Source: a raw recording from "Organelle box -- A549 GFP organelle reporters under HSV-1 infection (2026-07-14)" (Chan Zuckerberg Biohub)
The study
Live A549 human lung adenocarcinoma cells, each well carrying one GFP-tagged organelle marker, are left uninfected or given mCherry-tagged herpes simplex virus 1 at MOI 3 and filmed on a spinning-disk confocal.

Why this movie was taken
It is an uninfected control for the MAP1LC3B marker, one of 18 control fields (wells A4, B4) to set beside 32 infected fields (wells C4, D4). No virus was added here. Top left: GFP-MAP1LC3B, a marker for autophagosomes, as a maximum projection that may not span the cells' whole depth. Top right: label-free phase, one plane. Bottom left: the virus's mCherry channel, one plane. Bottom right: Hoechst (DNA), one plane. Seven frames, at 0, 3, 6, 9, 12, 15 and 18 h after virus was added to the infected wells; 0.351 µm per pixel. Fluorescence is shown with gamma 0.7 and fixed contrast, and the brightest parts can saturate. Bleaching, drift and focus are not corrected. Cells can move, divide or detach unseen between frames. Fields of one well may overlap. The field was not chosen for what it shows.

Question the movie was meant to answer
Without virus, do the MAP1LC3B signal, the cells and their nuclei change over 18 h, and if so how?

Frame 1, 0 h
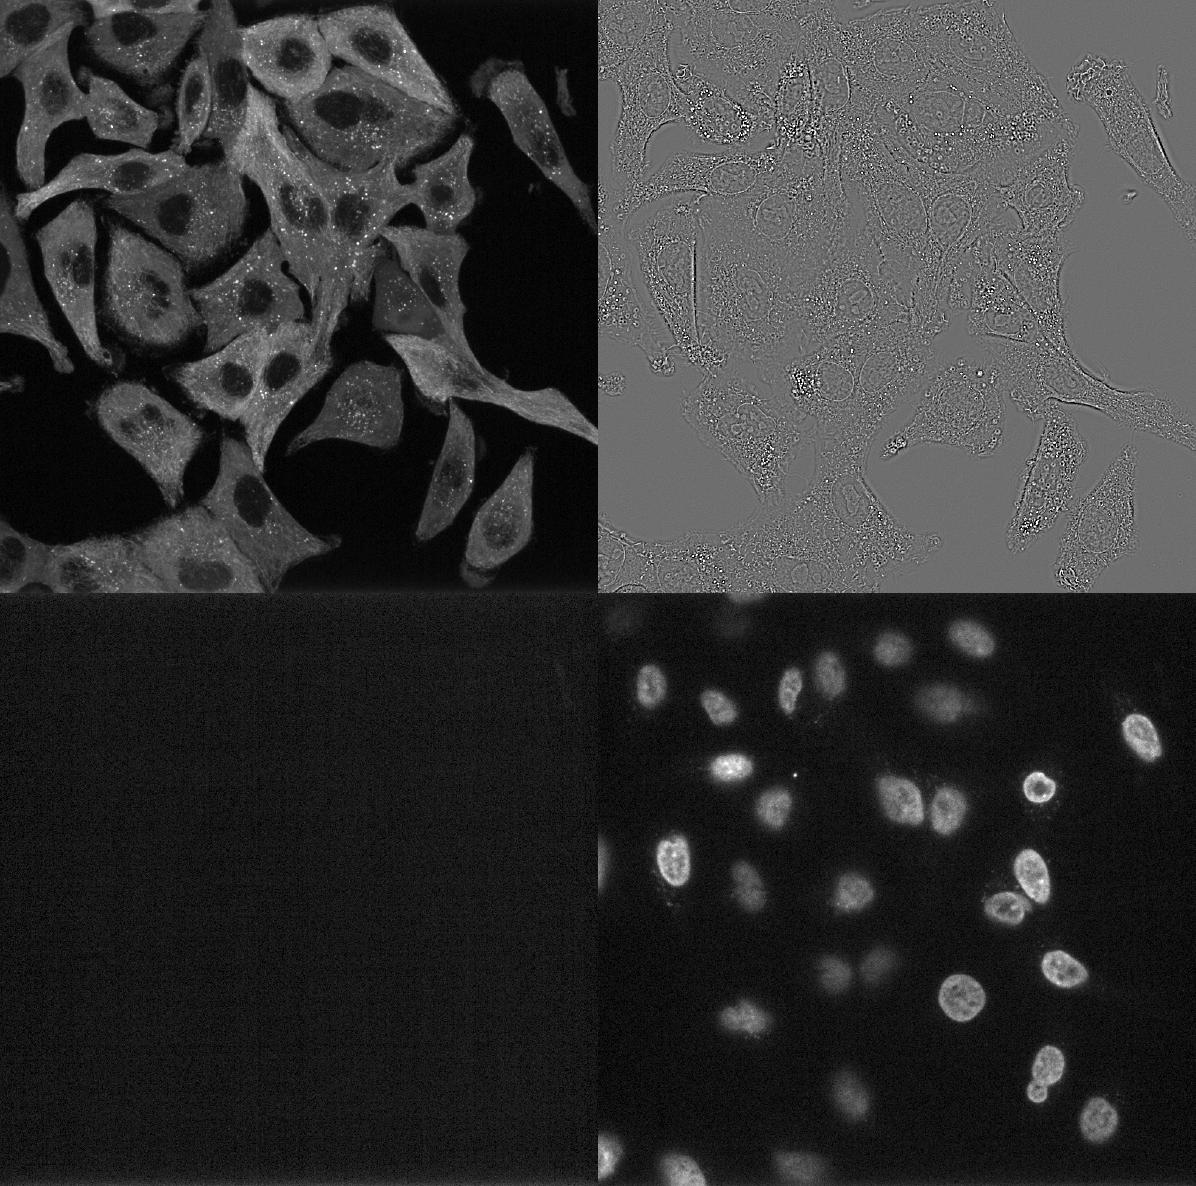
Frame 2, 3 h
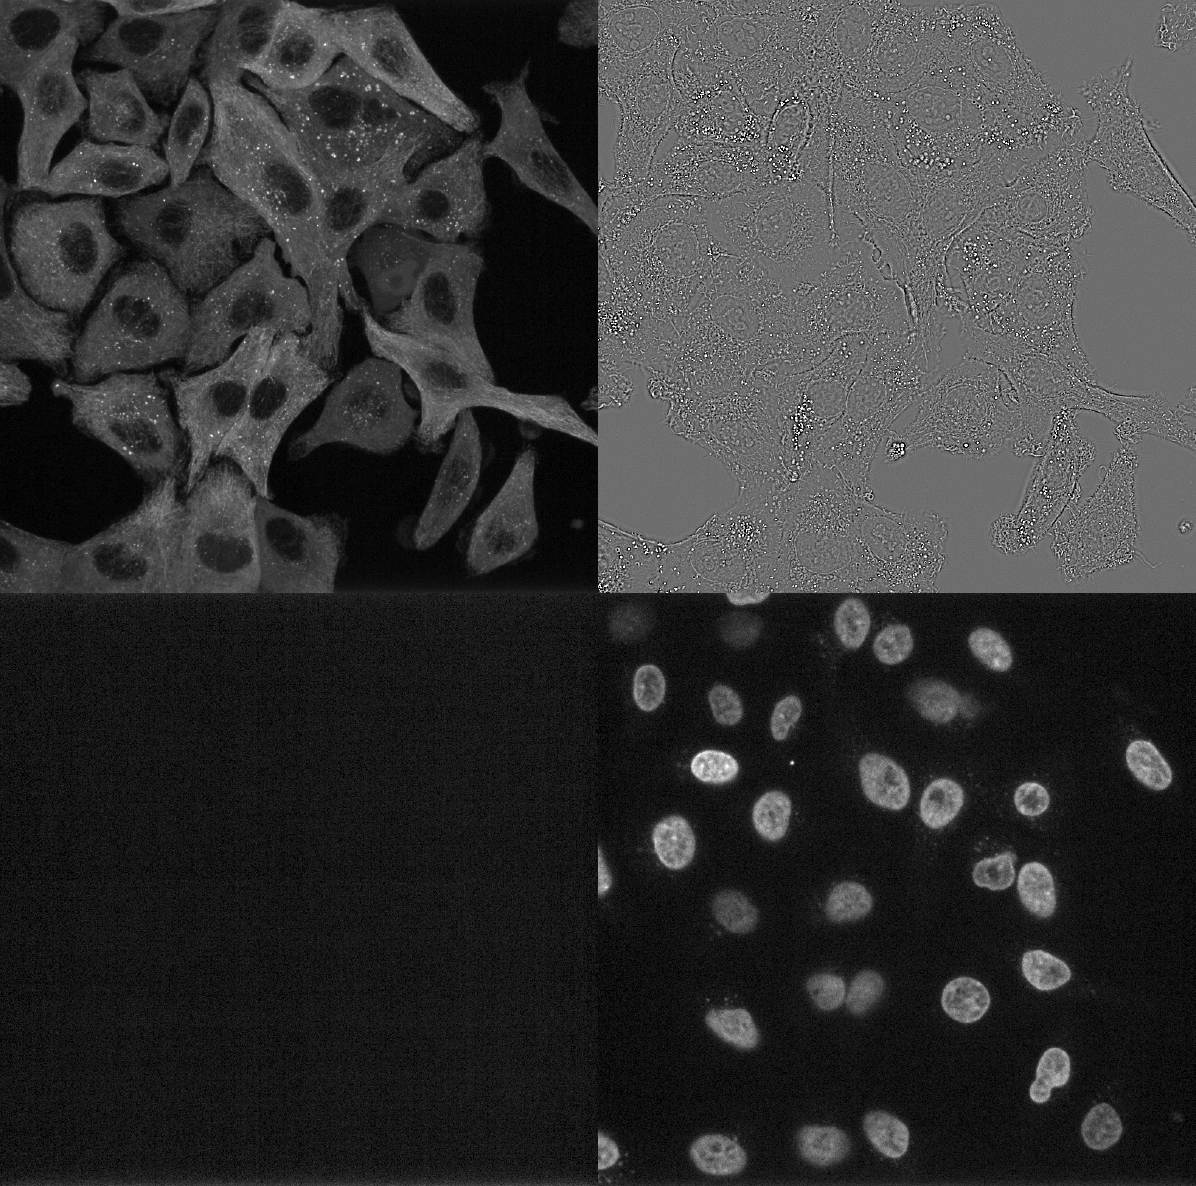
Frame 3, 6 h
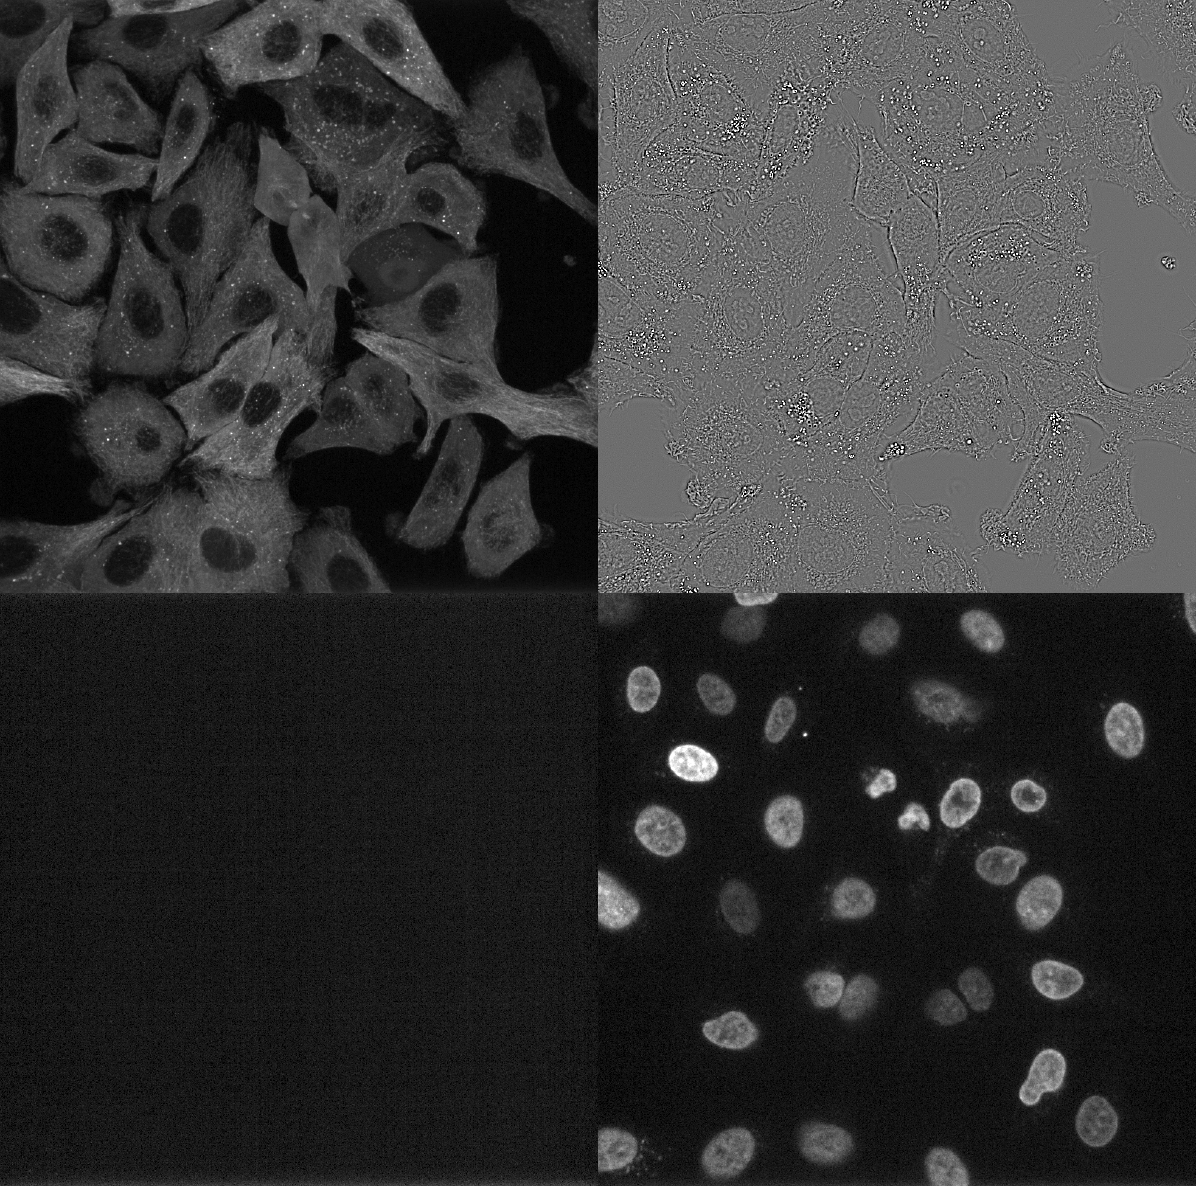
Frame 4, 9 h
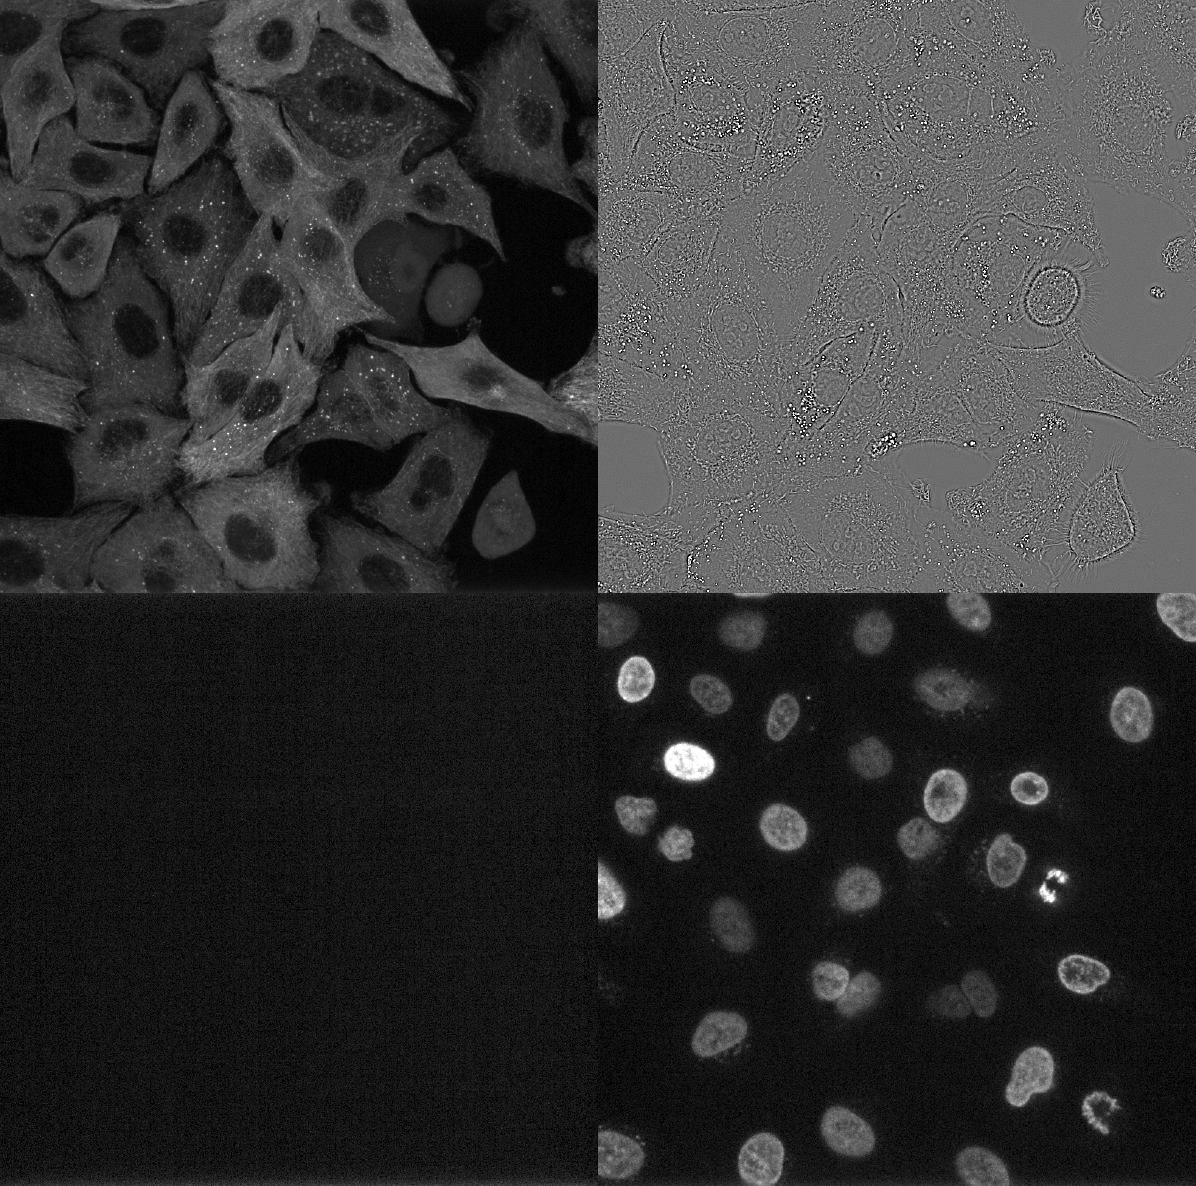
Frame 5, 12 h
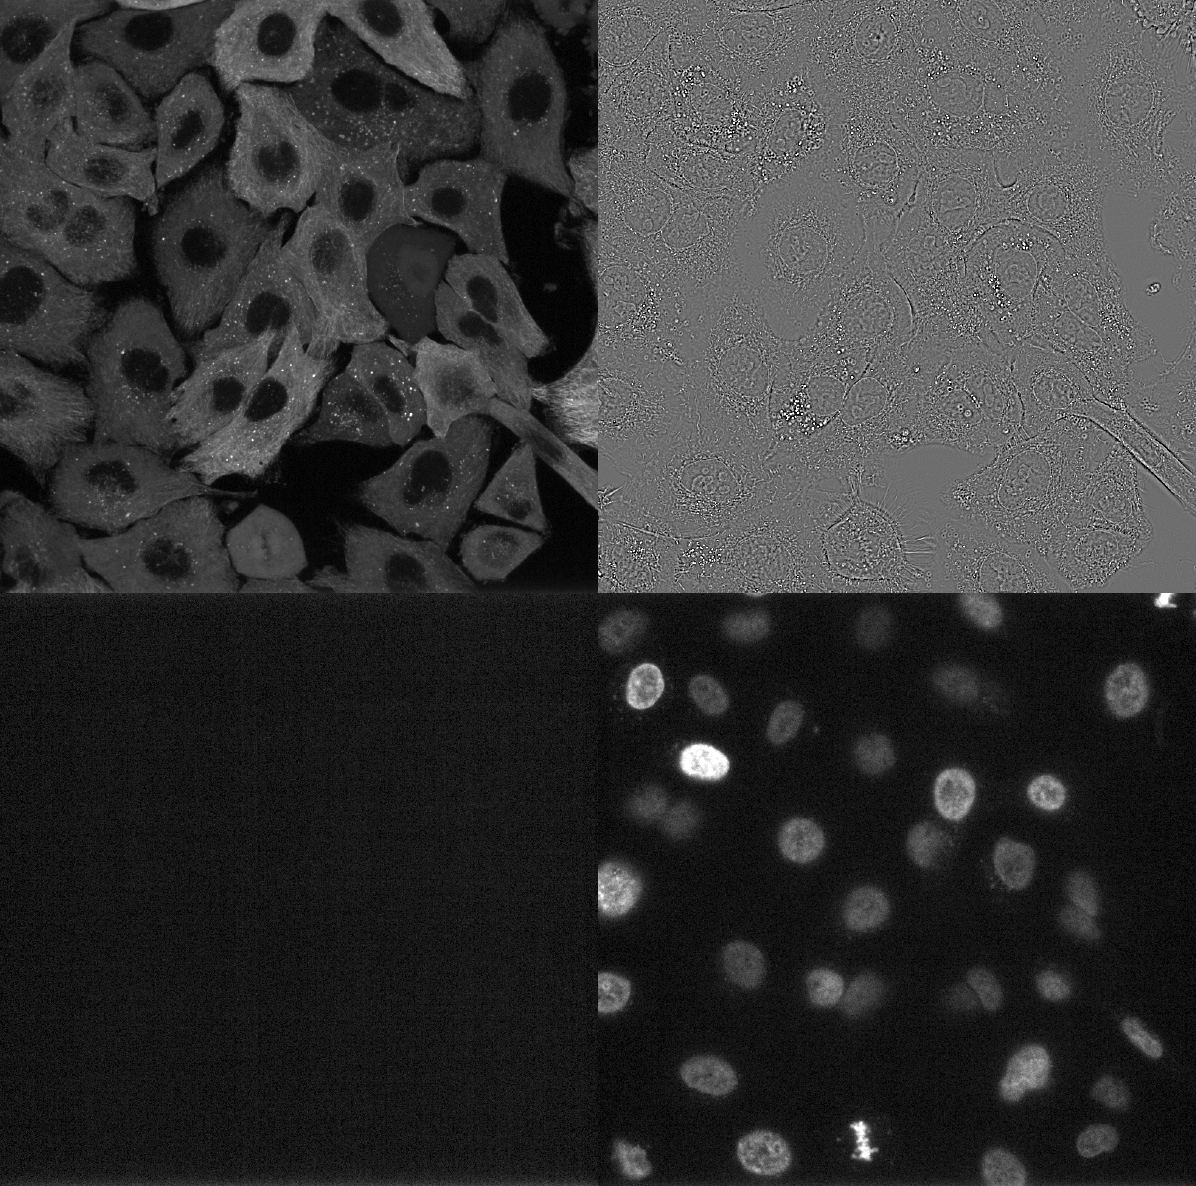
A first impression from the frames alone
One dim cell holds LC3 in its nucleus, opposite to its neighbours, and probably passes this state through division. Frames: this cell has much weaker LC3 than its neighbours. Its nucleus is brighter than its cytoplasm at most times (about 1.4-fold from 6 to 15 h, from the notes), and at 9-12 h a brighter spot seems to lie inside the nucleus. It spreads widely and by 18 h is probably two dim cells, neither with the dark nucleus that other daughters regain. Known: LC3 moves between nucleus and cytoplasm, nuclear enrichment is reported in other lines, and free GFP also enters nuclei. Inference: nuclear partition may depend on expression level, with high expression or microtubule binding holding LC3 in the cytoplasm. Otherwise this cell may carry cleaved or silenced reporter, or only autofluorescence. It matters for the infected wells, where a change in nuclear LC3 could be misread as a viral effect.

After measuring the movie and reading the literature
A rare cell type fills its nucleus with GFP
In four uninfected fields, 4 of 75 cells followed by computer (and two more seen by eye) kept green signal in the nucleus while most neighbours kept it out; they are not especially dim, and a faulty reporter is the likeliest but untested cause.

Untested first: nothing here identifies the molecule in the nucleus. No blot, LC3 stain, parental cell or raw z-stack was available, so cause and mechanism are inference.

What is seen. One dim cell has a nucleus 1.3-1.5 times brighter than its cytoplasm in 6 of 6 frames from 0 to 15 h, in a field where the median is 0.3-0.48. Background subtraction raises the ratio. The supposed bright intranuclear spot is a dark, Hoechst-poor area, probably a nucleolus. The observation is therefore only partly confirmed.

Does it pass through division? Not shown. Two small nuclei at 18 h have ratios of 1.1-1.2, but this is one inferred division at one time. One normal pair was dark (0.22-0.23) within 3 h of anaphase, whereas another young pair stood at 1.24 and 0.82 before darkening.

Is it due to low expression? Not supported. With one value per cell, 75 tracks in four control movies show no link between ratio and GFP level (rho -0.13, p=0.26), and 3 of the 4 dimmest tracks have dark nuclei. This movie alone gave a weak negative correlation.

Is it unique? No. Four of 75 tracks are nucleus-filled, one per control field, at low to ordinary brightness, and two further cells were seen by eye. For their brightness, all 4 have smoother cytoplasm than the other 71. Against a clean class: the target is rough at 0 h, unadjusted texture does not track the ratio, and 3 of 75 other tracks start high and become dark.

A faulty reporter (about 60%) fits four cells at 1.0-1.2, since EGFP alone is equal across compartments. The target and one other cell, at about 1.4 with spots, could hold intact LC3, which is about 1.8-fold nuclear in COS-7 (the nearest paper opened). Reporter recombination is documented for viral delivery, but delivery here is unrecorded.

Could processing cause it? GFP is a maximum projection, which favours thick regions and puts signal above or below the nucleus into it; it may raise ratios, particularly in rounded cells. It is an unlikely cause for the flat target: neighbours under the same projection are dark, the plateau beyond the edge is flat, and a darker nucleolus is visible. The raw stack would settle it. Three-hour sampling hides mitosis.

For infected wells the warning is limited. In the two opened, median ratio rises from 0.47 to about 1.0 and from 0.25 to about 0.8 as cells round. About 5% of control tracks cannot account for that.

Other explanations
(a) Intact GFP-LC3 in a nuclear-rich or unretained state (about 28%). For: ratio 1.4 and spots in 2 of 6 cells; EGFP-LC3 is about 1.8 in COS-7. Against: 4 of 6 cells at 1.0-1.2; no neighbour shares it. Untested without LC3 stain.
(b) Low expression leaves LC3 unretained (about 4%). Against: per-track test null; bright nucleus-filled cells; 3 of 4 dimmest tracks dark. For: weak negative correlation in this one movie.
(c) Autofluorescence only (about 4%). Against: A4_0 a has cytoplasm 153-210, like normal cells, and the signal fills nucleoplasm but spares the nucleolus. Cannot be excluded as a contribution to the target; no parental control.
(d) Hoechst bleed-through (<1%). Against: brighter Hoechst nuclei are GFP-dark; correlation inside the target nucleus -0.16 to 0.11.
(e) Projection, overlap or display (about 3%). See full report.
(f) Recent mitosis or rounding (<1% for the target at 3-15 h, flat with a large nucleus); it remains possible for the 18 h daughters and explains some transient high ratios.

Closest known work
Nearest: PMC2843706 (opened by passages). EGFP-LC3 is about 1.8-fold nuclear in COS-7 and nuclear-enriched in HeLa; EGFP alone is equal in both compartments; mutant Atg4B sequesters EGFP-LC3 in the cytoplasm. Same: nuclear GFP-LC3 and a free-GFP comparator. Different: there it is the general state, here a rare state in a line with mostly dark nuclei. Left as new: only the count of such cells in this A549 reporter line, and their lack of dependence on brightness.
PMC4542544 (opened by passages): recombination of lentiviral/retroviral FRET reporters leaves cells with one fluorophore, modelled with A549 and HeLa data. Different: two homologous fluorophores, not GFP-LC3; delivery here is unknown.
PMC12294389 (opened by passages): nuclear LC3B staining in HSV-1 infection is a polyclonal-antibody artefact; no nuclear GFP-LC3B puncta. Different: antibody-based.
PMC13622259 (abstract only): nuclear LC3 interactome.
PMC9385206 (abstract only): GFP is efficiently degraded in mammalian lysosomes, against autophagic release as a simple source of free GFP.

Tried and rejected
Uniform background or black point: rejected, subtraction raises the ratio. Expression-level partition: not supported. Hoechst bleed-through: rejected. Bright intranuclear spot: it is dark. Whole-cell integrated GFP: mask leaked into other cells by 15 h, not used. Spot counts: a fixed threshold also counts noise in bright cells, no claim on puncta. Target spots v Hoechst-channel dots: correlation 0.33 at 3 h, 0.15 at 6 h, near 0 otherwise, inconclusive. Brightness-binned texture test reused the same cells over time; replaced by one value per track. An earlier estimate of 2-4% of nuclei rested on eye-picked cells; the tracked count 4 of 75 is used instead. A check raw hits with N/C >1 include misregistered, mitotic, small or debris nuclei and were not counted. Positive control: the code returns 0.22-0.23 for visibly dark sister nuclei.

